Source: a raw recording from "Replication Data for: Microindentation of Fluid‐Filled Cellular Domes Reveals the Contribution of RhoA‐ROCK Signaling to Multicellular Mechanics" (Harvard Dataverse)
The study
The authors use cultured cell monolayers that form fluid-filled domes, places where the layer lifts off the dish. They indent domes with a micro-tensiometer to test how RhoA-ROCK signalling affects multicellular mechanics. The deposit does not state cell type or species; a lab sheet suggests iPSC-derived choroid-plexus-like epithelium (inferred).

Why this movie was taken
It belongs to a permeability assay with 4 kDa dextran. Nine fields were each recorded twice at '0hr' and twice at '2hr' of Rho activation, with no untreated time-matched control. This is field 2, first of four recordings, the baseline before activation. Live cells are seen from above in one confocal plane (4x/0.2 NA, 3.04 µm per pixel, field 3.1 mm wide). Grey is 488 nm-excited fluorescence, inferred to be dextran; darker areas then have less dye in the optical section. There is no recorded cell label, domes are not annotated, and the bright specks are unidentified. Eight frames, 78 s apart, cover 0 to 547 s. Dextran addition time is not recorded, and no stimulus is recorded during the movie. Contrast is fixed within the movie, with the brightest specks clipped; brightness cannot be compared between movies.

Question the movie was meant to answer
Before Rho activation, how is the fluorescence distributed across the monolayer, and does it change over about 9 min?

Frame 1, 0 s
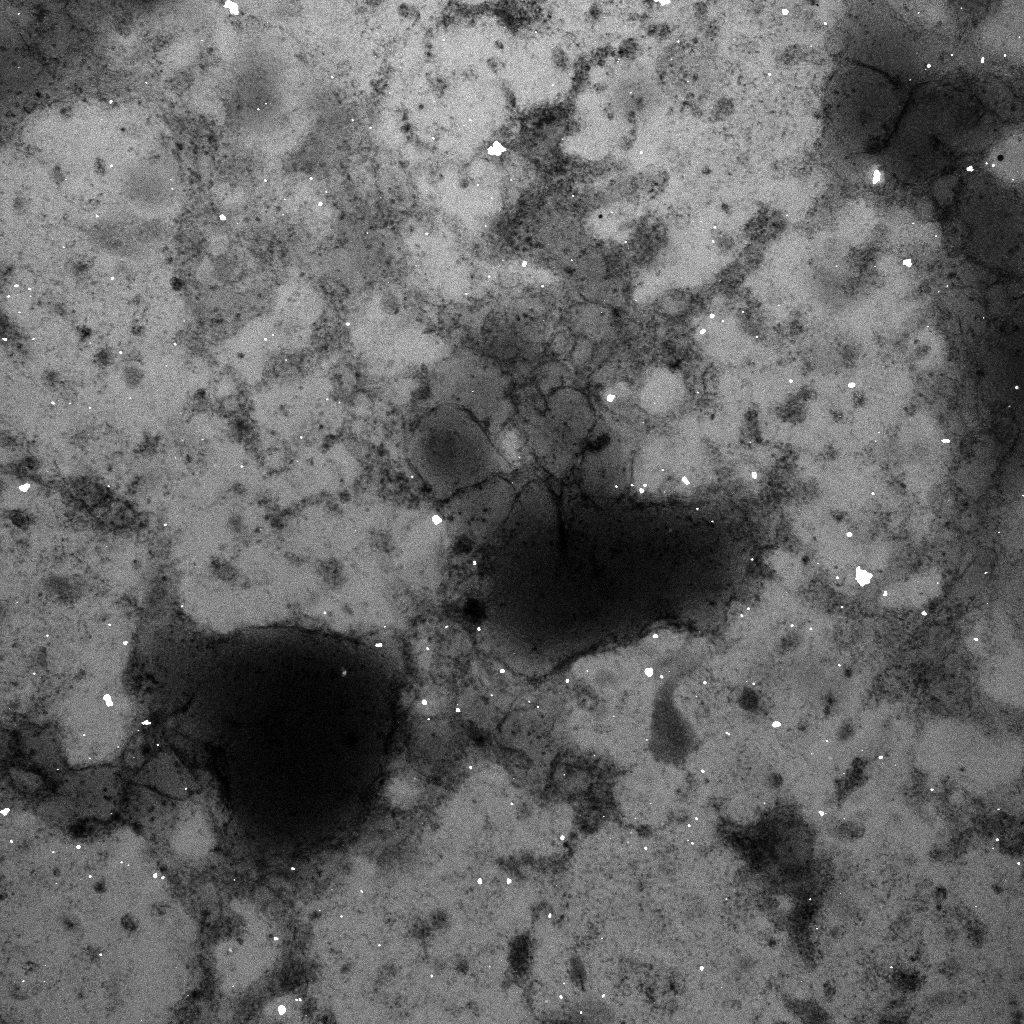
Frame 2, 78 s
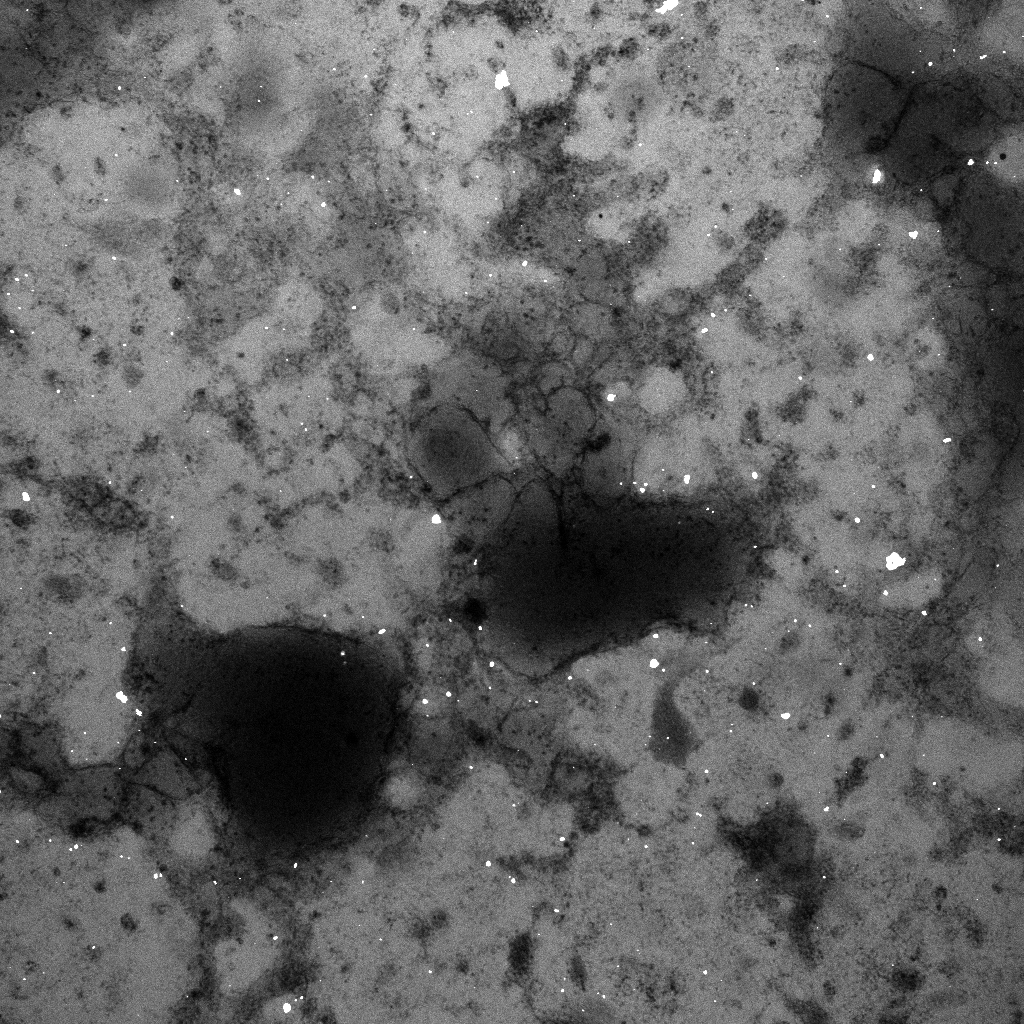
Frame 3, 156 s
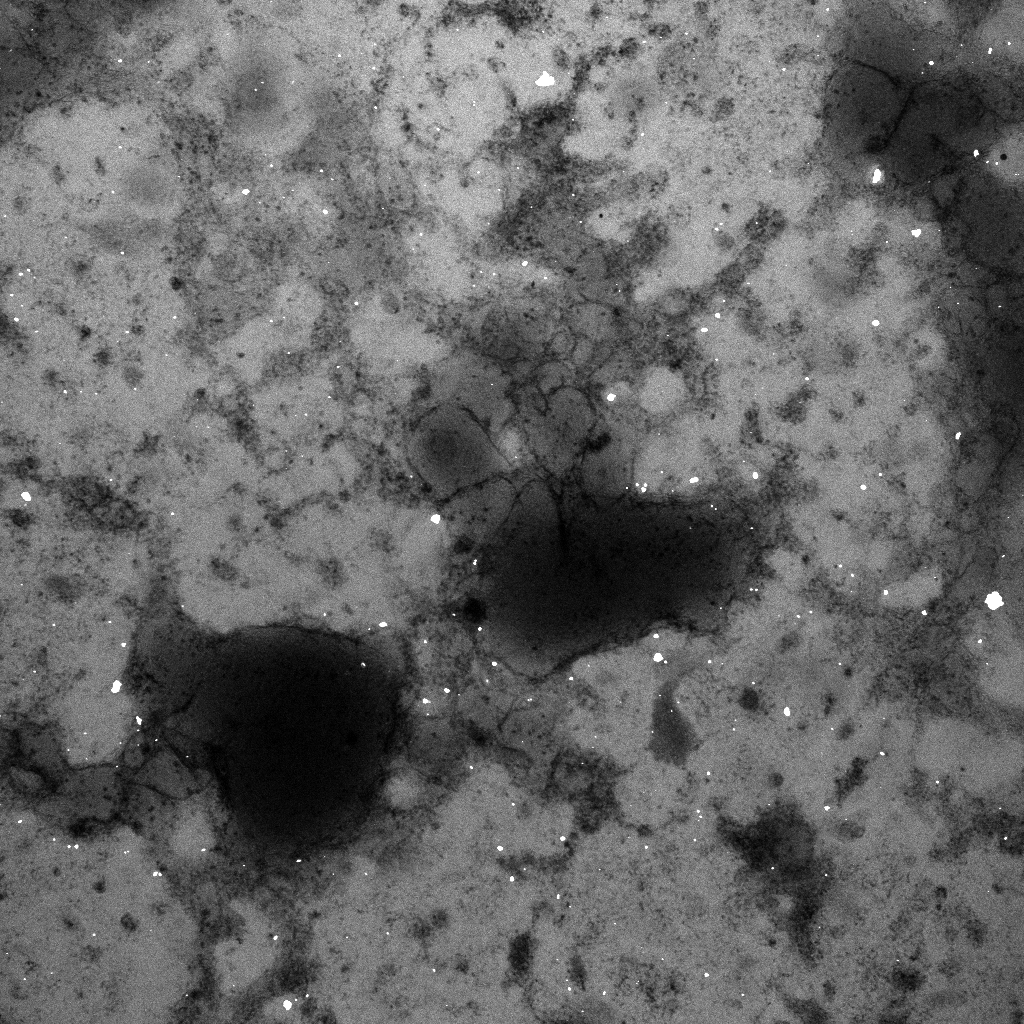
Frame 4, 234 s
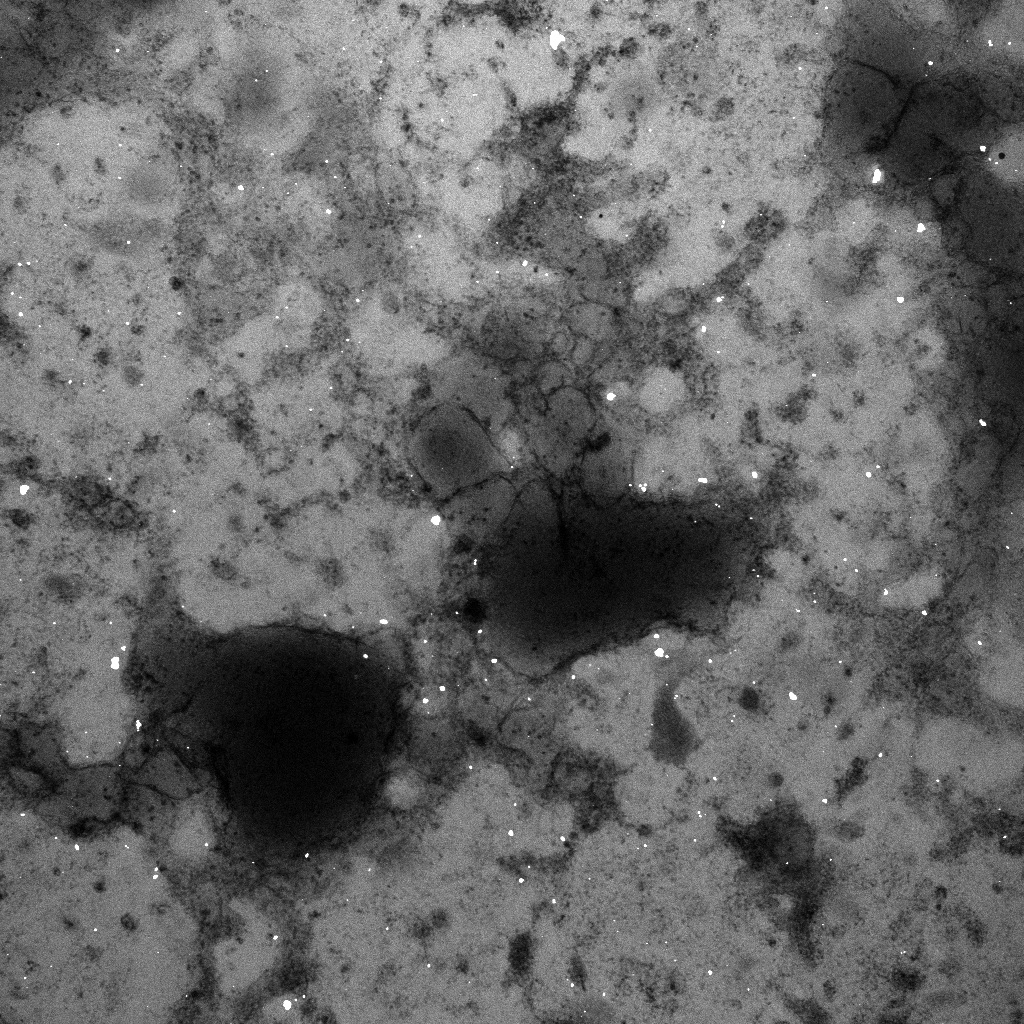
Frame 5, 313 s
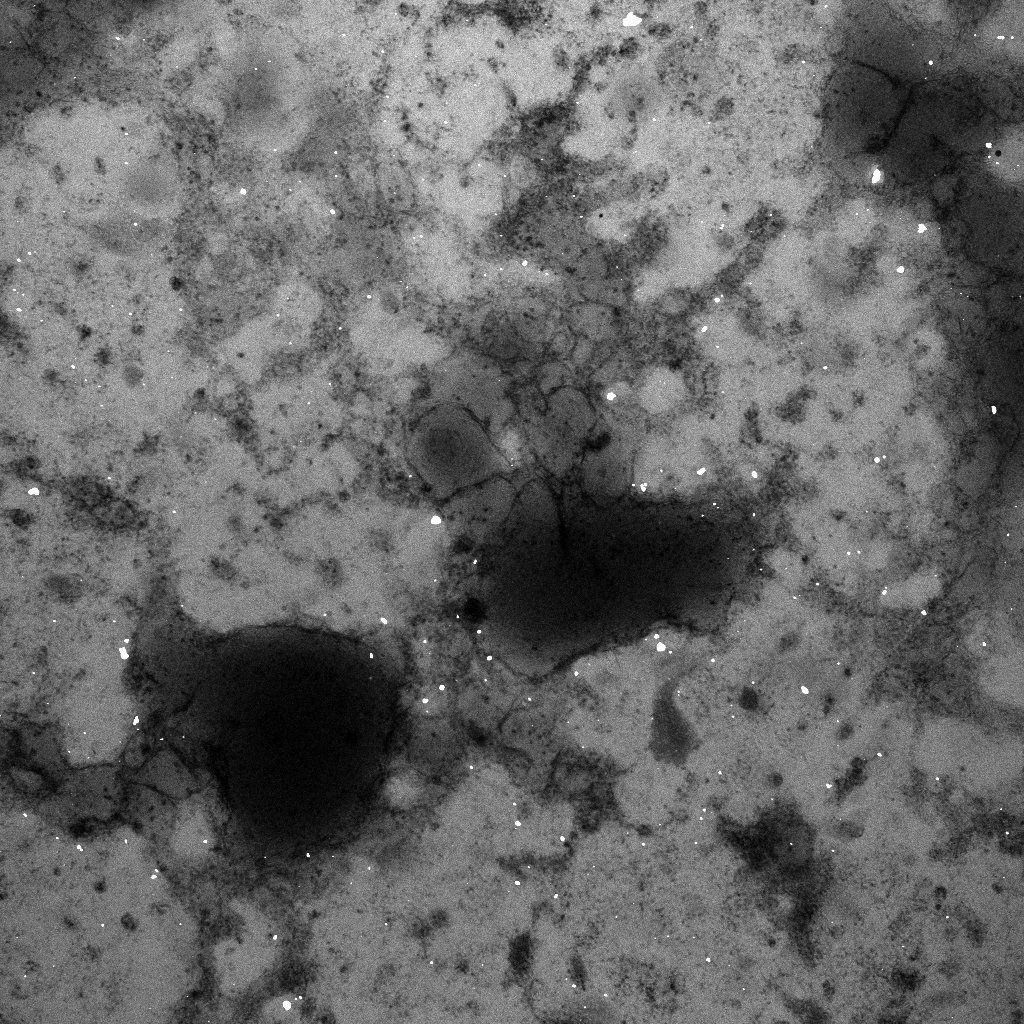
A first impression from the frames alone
A drifting aggregate slows step by step and almost stops against the dome's lower rim. Seen: one bright aggregate moves toward the dome rim in shrinking steps, read by eye as about 30 µm, then 15-20 µm, then only a few µm in the last two intervals. It ends beside a smaller speck that was fixed there throughout. Other particles in the same field keep moving in those intervals, so the general drift did not stop. A second aggregate, further below and to the side, also loses its upward motion after 234 s and turns sideways. Inference: the compartment may be a raised obstacle with slow fluid in front of it, which would favour a real three-dimensional dome over an optical shadow. Alternatively, the aggregate may be settling, rolling along the sheet and being caught by the apical surface. The notes stress unchanged drift and do not describe this slowing.

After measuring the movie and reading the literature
One clump slows; stopping is not upstream-specific
One bright clump really does slow and nearly stop about 30 µm from the edge of a dark, probable dome, but specks also stop far from such patches (26 of 104, against 28 of 78 close by) with no clear upstream preference, so settling and sticking is a simpler reading than a slow-flow zone in front of a dome, although no movie measured height.

What is there. In this baseline dextran recording one bright clump, about 29 µm across, drifts towards the lower edge of the central dark compartment (a probable dome; domes are not annotated). Its steps shrink from about 30 to 5 µm per 78 s, with a plateau in between; the last two are mostly sideways, and it ends roughly 30 µm short of the dark rim line. Stage drift is at most 0.5 px and stationary specks jitter by 0.5 px, so the slowing is real. A companion merges with it at the end; contact with the fixed speck is not shown. The second aggregate's sideways turn is also confirmed.

What is not testable. Nothing in this single, thick optical plane gives height. Sinking, contact, adhesion and dome elevation are therefore inferences. Projection could mix specks on the sheet with specks above it.

What it means. A slow zone upstream of a raised dome predicts stops near patches and on the facing side. Across six movies, stops made up 28 of 83 moving particles within 40 px of a dark patch and 27 of 101 beyond 80 px (p = 0.76). A corrected mask gives 28 of 78 and 26 of 104, and 15 of 37 upstream against 8 of 27 downstream. Both lean towards the first reader's idea without being significant, so a moderate effect is not excluded. Stopping outnumbers release 71 to 28, and tracking backwards keeps this. One equally large clump stopped 98 px from any patch. Settling and retention on the sheet, the first reader's alternative, is the simplest reading.

What is left over. At dark rims 96 of 280 specks are stationary, against 144 of 725 far away; six of six movies agree in direction, four of six individually. Density is equal upstream, flank and downstream. This used a mask with specks removed, because bright specks could have shaped the first one. However, patches without a very dark core show nearly the same fraction (19 of 60 against 78 of 221), so a dome-specific cause is not shown, and moving specks are also denser just outside rims. It is exploratory, from one experiment.

Prior work. The record does not mention particle motion; the paper could not be obtained. Settling of particles and agglomerates onto cultured cells is established (PMC3012653). I found no report of such collars around epithelial domes. The single event is ordinary; the rim excess would need a z-stack with inert beads.

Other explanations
(A) Raised dome with slow fluid on its upstream face (first reader's inference), about 0.12 as main cause. For: in main, upstream median drift-direction velocity is 1.3 px at the rim (-10 to 15 px) against 5.2 px at 15-40 px; pooled stops near rims are 15/37 upstream against 8/27 downstream, the predicted direction (z about 0.9, p about 0.37, my arithmetic). Against: main's flank and downstream rims are slow too (2.1 and 2.7 px); stationary density is 10.2 upstream, 9.8 flank, 10.2 downstream per 1e5 px; one speck crosses the right end of the same compartment at 7.8-27.3 px/step.
(B) Trapping at the compartment margin whatever the flow direction, about 0.35 as a contributor. For: 96/280 stationary at rims against 144/725 far. Against: no significant excess of stops in progress near rims; 2 of 6 movies show little excess.
(C) Stage drift, focus change, repeated frames or centroid error: below 0.03.
(D) General decay of drift: a partial contributor for larger specks, but small ones do not stop.
(E) Collision with the fixed speck: not shown; a gap remains.

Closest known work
Nearest: PMC3012653 (passages opened), the ISDD model: particles and agglomerates settle by Stokes sedimentation and diffusion onto cultured cells. Same: settling onto a monolayer. Differs: no convection, topography, domes or live tracks. What is left as new is only the live event near a probable dome and the exploratory rim excess.
PMC6208118 (passages opened): deposition onto cells on bottom and walls, including fast-precipitating aggregates. Differs: dish walls, not domes.
PMC3281875 (passages opened): micro-PIV around adherent cells; near-wall flow is altered and moving tumour cells are captured preferentially downstream. Differs: imposed flow, single cells; our rim excess has no side preference.
PMC10690596 (passages opened): AFM of epithelial domes as raised, pressurised structures. No particle transport in the passages read.
PMC5555679 (abstract only): rough walls alter microparticle motion; simulation.
No paper found on particle collars around epithelial domes.

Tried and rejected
Upstream-only slowing: flank and downstream rims of main are slow too, and stationary density is equal on all sides. Clear excess of stops in progress near patches: not found, OR 1.11 to 1.43, p 0.41 or more; 36% against 25% with the corrected mask. Dark patch as a block to motion: median speed over dark interiors exceeds that far away in 5 of 6 movies. First collar masks could be shaped by bright specks and were replaced by one with specks removed. Larger specks only (area 8 px or more): rim excess kept when pooled, 81/199 against 111/430, p 0.001, but p < 0.05 in only 2 of 6 movies. Reversed tracking: one-way stopping kept. One script returned nothing and was rerun. Imaging origin: 8-bit frames with clipped specks and one thick optical section at 0.2 NA; clipping affects brightness more than position, but projection of height into one plane could hide whether specks lie on the sheet or above it and could alter which specks are seen inside dark patches. There is no time-averaging or frame-picking in the tracks; tracks shorter than 4 frames and jumps above 18 px are excluded, so the fastest specks are missed.

